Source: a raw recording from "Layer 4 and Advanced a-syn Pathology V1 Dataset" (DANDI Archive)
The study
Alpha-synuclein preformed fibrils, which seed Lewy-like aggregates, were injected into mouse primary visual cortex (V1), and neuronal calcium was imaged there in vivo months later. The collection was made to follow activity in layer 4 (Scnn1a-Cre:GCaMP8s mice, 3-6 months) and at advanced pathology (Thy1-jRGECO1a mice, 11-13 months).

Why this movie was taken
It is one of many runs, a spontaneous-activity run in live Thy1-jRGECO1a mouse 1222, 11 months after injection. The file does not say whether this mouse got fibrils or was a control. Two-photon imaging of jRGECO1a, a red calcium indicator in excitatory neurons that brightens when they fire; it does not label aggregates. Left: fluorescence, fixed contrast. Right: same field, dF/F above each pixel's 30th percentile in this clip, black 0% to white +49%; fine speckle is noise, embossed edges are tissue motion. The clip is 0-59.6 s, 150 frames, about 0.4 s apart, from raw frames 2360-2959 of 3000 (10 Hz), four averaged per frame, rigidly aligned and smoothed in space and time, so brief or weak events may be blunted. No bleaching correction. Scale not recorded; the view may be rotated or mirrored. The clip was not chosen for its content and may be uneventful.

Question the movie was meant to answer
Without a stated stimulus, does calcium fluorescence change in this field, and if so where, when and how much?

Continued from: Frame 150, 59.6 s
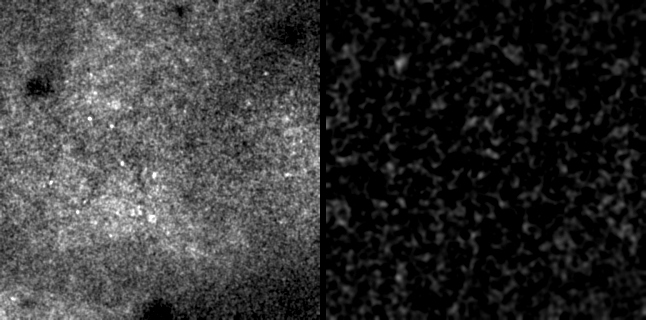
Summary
In this live, aging mouse visual cortex, excitatory neurons carry jRGECO1a, which brightens as calcium enters during firing and dims as calcium is cleared. Activity has two scales. Twice the whole field rose together: the neuropil climbed by about 11% dF/F at 4.8 s and 13% at 16.4 s, each time within about 1-2 s, and fell back within about 1.5-2 s. Dozens of compact bodies, probably somata or thick processes, brightened in sequence within each event, central and far-side ones mostly early and the lower pair late. Weaker field-wide lifts came near 10.0 (6%), 33.6 (6%), 38.0 (5%) and 55.2 s (5%). Between them bodies fired one or a few at a time, with quiet by 9.6 s and at 59.6 s. Good single-cell candidates faded gradually beside steady puncta: bodies at 12.0-14.8, 26.4-28.8, 50.0-51.2 and 55.2-57.2 s.

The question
Yes: fluorescence changes without a stated stimulus, both broadly and locally. The neuropil lifts by up to 13% everywhere, in two large and several small events. Single bodies anywhere in the field, often in its lower part, exceed the display's ceiling of about +49%; where fluorescence is not clipped, peaks reach roughly 50-60%. They last from about 0.4 s to a few seconds. Movement is a limited caution: the tissue slips by a fraction of a cell at several lifts, but steady puncta keep about nine tenths or more of their contrast, and vessels brighten less than tissue, so a depth shift or illumination change does not explain the large events. Behaviour is not recorded, so the trigger is unknown. The animal's treatment is unstated and aggregates are unlabelled, so no pathology effect can be inferred.

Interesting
1. The two large events recruit overlapping cells in a similar order: 22 of 37 sites active in the first return in the second, against about 7% in later windows of similar length, and their onsets correlate (rank correlation 0.8). The tissue slipped in opposite directions in the two events, which argues against a revisited depth. Confidence in the recurring group is high, in a fixed sequence moderate with only two events. Longer runs and fast volumetric imaging with a calcium-independent second fluorophore would test it.

2. Several tiny puncta stay bright and in place from 0.0 to 59.6 s. They are probably lysosomal indicator, known in these mice (PMC6181368), or lipofuscin; confidence is moderate. Spectral imaging, uninjected age-matched controls and lysosomal or aggregate staining could identify them.

3. Field-wide lifts often come with a slight tissue slip, and one lower-margin body joins most of them. Another run of this mouse shows lifts of similar size. Twitches or arousal could drive both; confidence is low to moderate. Pupil, whisker and running records with glutamate imaging would test it.

